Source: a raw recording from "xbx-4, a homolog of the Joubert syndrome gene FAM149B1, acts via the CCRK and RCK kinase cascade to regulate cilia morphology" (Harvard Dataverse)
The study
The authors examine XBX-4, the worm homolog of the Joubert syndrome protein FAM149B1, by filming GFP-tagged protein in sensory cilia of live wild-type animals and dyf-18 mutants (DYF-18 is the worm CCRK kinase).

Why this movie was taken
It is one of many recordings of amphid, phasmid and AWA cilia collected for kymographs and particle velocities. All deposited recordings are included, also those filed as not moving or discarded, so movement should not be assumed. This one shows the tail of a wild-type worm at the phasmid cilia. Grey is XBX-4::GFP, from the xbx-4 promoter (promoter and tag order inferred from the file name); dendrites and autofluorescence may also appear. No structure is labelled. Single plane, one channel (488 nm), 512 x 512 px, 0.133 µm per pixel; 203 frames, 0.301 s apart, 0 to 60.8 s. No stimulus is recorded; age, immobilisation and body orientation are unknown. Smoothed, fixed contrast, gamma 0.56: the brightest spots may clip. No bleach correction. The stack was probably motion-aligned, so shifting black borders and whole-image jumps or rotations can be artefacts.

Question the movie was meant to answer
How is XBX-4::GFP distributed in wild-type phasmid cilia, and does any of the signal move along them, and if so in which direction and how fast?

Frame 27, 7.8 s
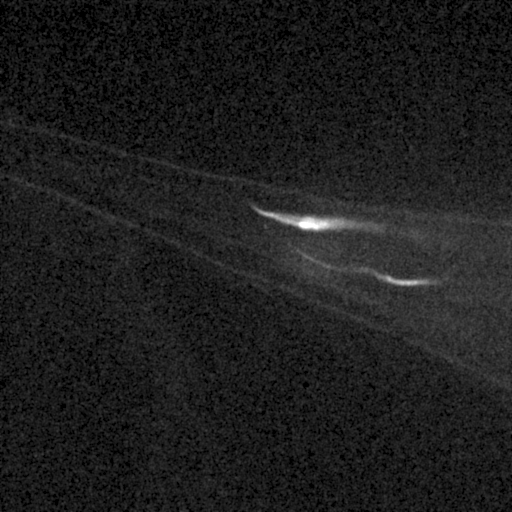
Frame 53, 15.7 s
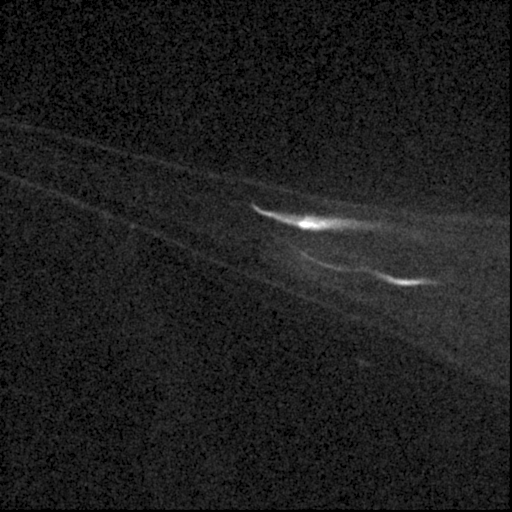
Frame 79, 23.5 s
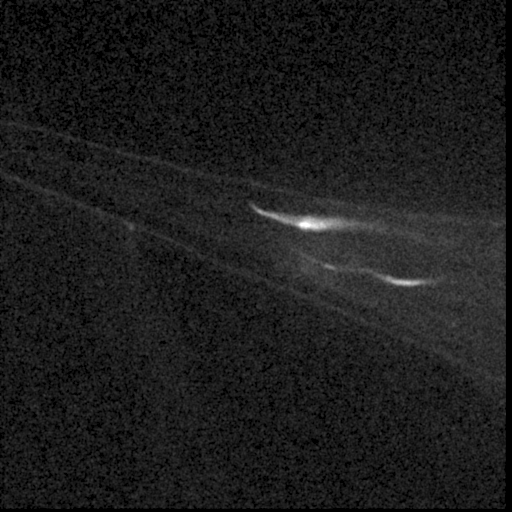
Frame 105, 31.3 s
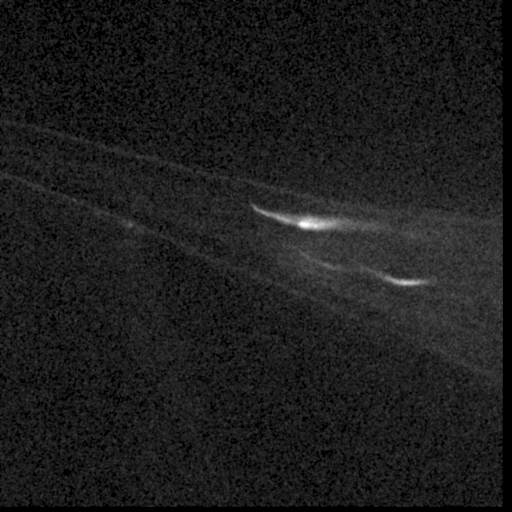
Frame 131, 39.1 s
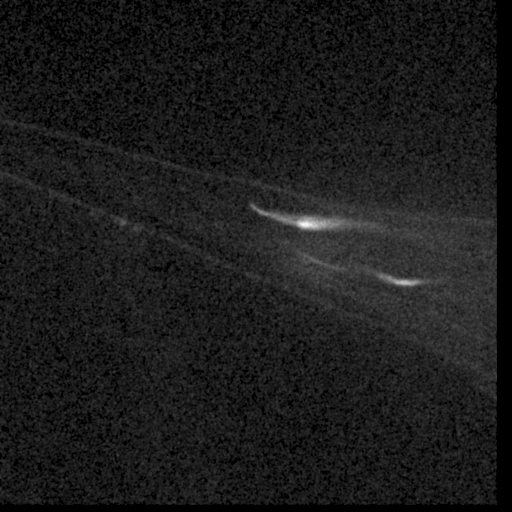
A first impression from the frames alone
Weak tailward XBX-4 packets on a large steady pool, with no headward partner detected. The notes' tracking follows two faint packets nearly the length of the cilium (from about 7 s and 29 s) at about 0.7 µm/s, and drift measured at 8-16 s and 23-39 s points the same way. The contact sheets alone do not resolve them. Published work gives kinesin-II plus OSM-3 trains about this speed in middle segments, so XBX-4 probably rides anterograde IFT as a minor fraction. The missing headward signal could mean XBX-4 is released at the tip and returns by diffusion, or only that dynein-driven returns are too weak against the steady signal.

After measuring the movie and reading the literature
Cilium protein XBX-4 moves outward; return unresolved
In some worm tail cilia a small part of the XBX-4 protein moves outward at about the usual speed of the cilium's transport trains, but whether it also rides back is unresolved, because normal return trips of similar brightness would mostly have been missed.

First, the limits. No IFT marker, dynein marker or motor mutant was available, so what moves XBX-4 is untested. The search for returns mostly could not have found them.

XBX-4, the worm relative of the Joubert protein FAM149B1, regulates the kinase DYF-18. Does it ride intraflagellar transport (IFT) trains, and both ways?

In the upper cilium of this movie a weak pattern moves from base to tip over a bright steady pool: tailward score 0.088 at 0.7 µm/s, p=0.005. It survives changes of line width and re-fitting and is absent on lines displaced 12 pixels. One dendrite segment is clean, another next to the swelling is weakly positive. The two packets named by the first reader fit 0.75-0.80 µm/s but singly sit at the noise limit.

The headward part is weaker. Over the whole movie it is not significant (0.039, p=0.36), but the imbalance comes from 18-42 s. In 0-24 s and 36-60 s headward and tailward scores are about equal.

With one test per cilium and correction across 7 cilia in 4 wild-type animals, tailward movement stands in 4 of 7 (3 animals). A direction bias stands in 2 of 7, both in wt_206. A headward signal stands in 1 of 7, wt_231. Within wt_206 one distal half shows nothing. dyf-18 movies could not serve as controls.

The outward speeds, 0.6-1.0 µm/s, fall near published worm IFT (0.75-0.79 middle segment), though I see no distal speed-up. Riding anterograde trains is the best inference, about 85%.

Returns should run at 1.1-1.35 µm/s. Added 6% packets at 1.2 µm/s headward were found in 0-40% of runs for 6-12 packets, and 50-100% for 25. Slow returns at 0.7 would have been found more often (50-100%). So the absence excludes frequent slow returns, not ordinary ones. One-way riding with diffusive return stays possible, about 15%; release and diffusion were not seen.

Could processing produce it? The movie is motion-aligned, smoothed, 8-bit and partly clipped. A rigid shift moves all points at once, giving zero lag, and raw and aligned results agree. Clipping affects only the base, outside the tested stretch. A frame jump did create false signals in wt_203, so a small motion risk remains (about 7%). Averaging over the cilium hides single events.

The authors' record says they made kymographs and measured velocities, so movement is theirs; their paper could not be opened. Nearest opened precedent: algal CDKL5, outward by IFT and back by diffusion. Only the protein and cilium would be new. The finding is mostly expected biology.

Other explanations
1. One-way ride, release at the tip, diffusive return (about 15%). For: 206L and 206R headward only 0.015 against tailward 0.13 and 0.11. Against: one animal; 6% returns at 1.2 µm/s mostly undetectable there; wt_231 headward; balanced windows in the main movie. Release or diffusion was never observed.
2. XBX-4 returns on retrograde trains (part of the 75% above). For: 231 headward 0.077 at 1.0, p=0.003; late 0.101 at 1.2, p=0.012, with the late dendrite negative, p=0.11. Against: 231 is an overlapping bundle, its asymmetry is not significant (p=0.30), and its dendrite gives headward scores at 2.0-2.5 µm/s over the full movie, p=0.003, likely motion.
3. Residual motion or alignment (about 7%). Against: axial jitter 0.6 px SD; raw and aligned agree; rigid motion gives zero lag, not a lagged ridge; displaced lines negative. For: frame jumps made false signals in wt_203, dendrite B weakly positive.
4. Chance (about 3%): unlikely as 4 of 7 survive correction.

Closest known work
Nearest opened: PMC12711092, Chlamydomonas CDKL5-GFP, activated by LF2/CDK20 (CCRK): in growing flagella many processive anterograde IFT events, far fewer retrograde, concluded to return by diffusion. Same: cilium-length pathway protein, outward-biased. Differs: a kinase, clear single events, algal flagella. Left as new: only the protein and the worm phasmid cilium, and there the one-way part is not established.
PMC5662288 (opened): kinesin-II rides out and diffuses back while IFT dynein returns on trains.
PMC3112216 (opened): C. elegans IFT speeds, both directions measured; DYRB-1 in phasmids. Same speeds, different proteins.
PMC11043347 (opened): single-molecule entry of motors, dynein and tubulin into phasmid cilia; not XBX-4.
PMC9391949, PMC13126320 (passages opened): cite XBX-4 as regulating DYF-18 or cilium shape; no transport in the passages read.
PMC8500422 (abstract only): ICK, phosphorylated by CCRK, regulates retrograde trafficking or turnaround at the tip.
PMC8692433: source paper, could not be opened.

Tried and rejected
- First null (shuffled after smoothing) too lenient: spiked runs crossed it in the wrong direction in about a quarter of cases. Replaced; a check and 13 thresholds are superseded by a check.
- Fourier direction-filtered kymographs streak both ways; not used.
- wt_203 with its frame jump: headward p=0.007-0.010 in cilL and tailward p=0.003 in the dendrite; the latter two vanish once it is excluded.
- wt_231 distal part has no tailward signal (p=0.91), and late frames none (p=0.80).
- dyf-18_182: one branch tailward 0.057-0.060, p=0.006; cilium none; dendrites score both ways at 2.5 µm/s, which is motion. dyf-18_183: branch tailward p=0.019 raw but 0.16 aligned; dendrite headward p=0.019 aligned but not raw.
- My earlier draft said about 45 tests; more than 60 segment or window tests were run with the second null alone. Hence the one-test-per-cilium analysis with Holm correction, done after seeing the data.
- Not testable: motor, IFT co-movement, release at the tip, diffusion.

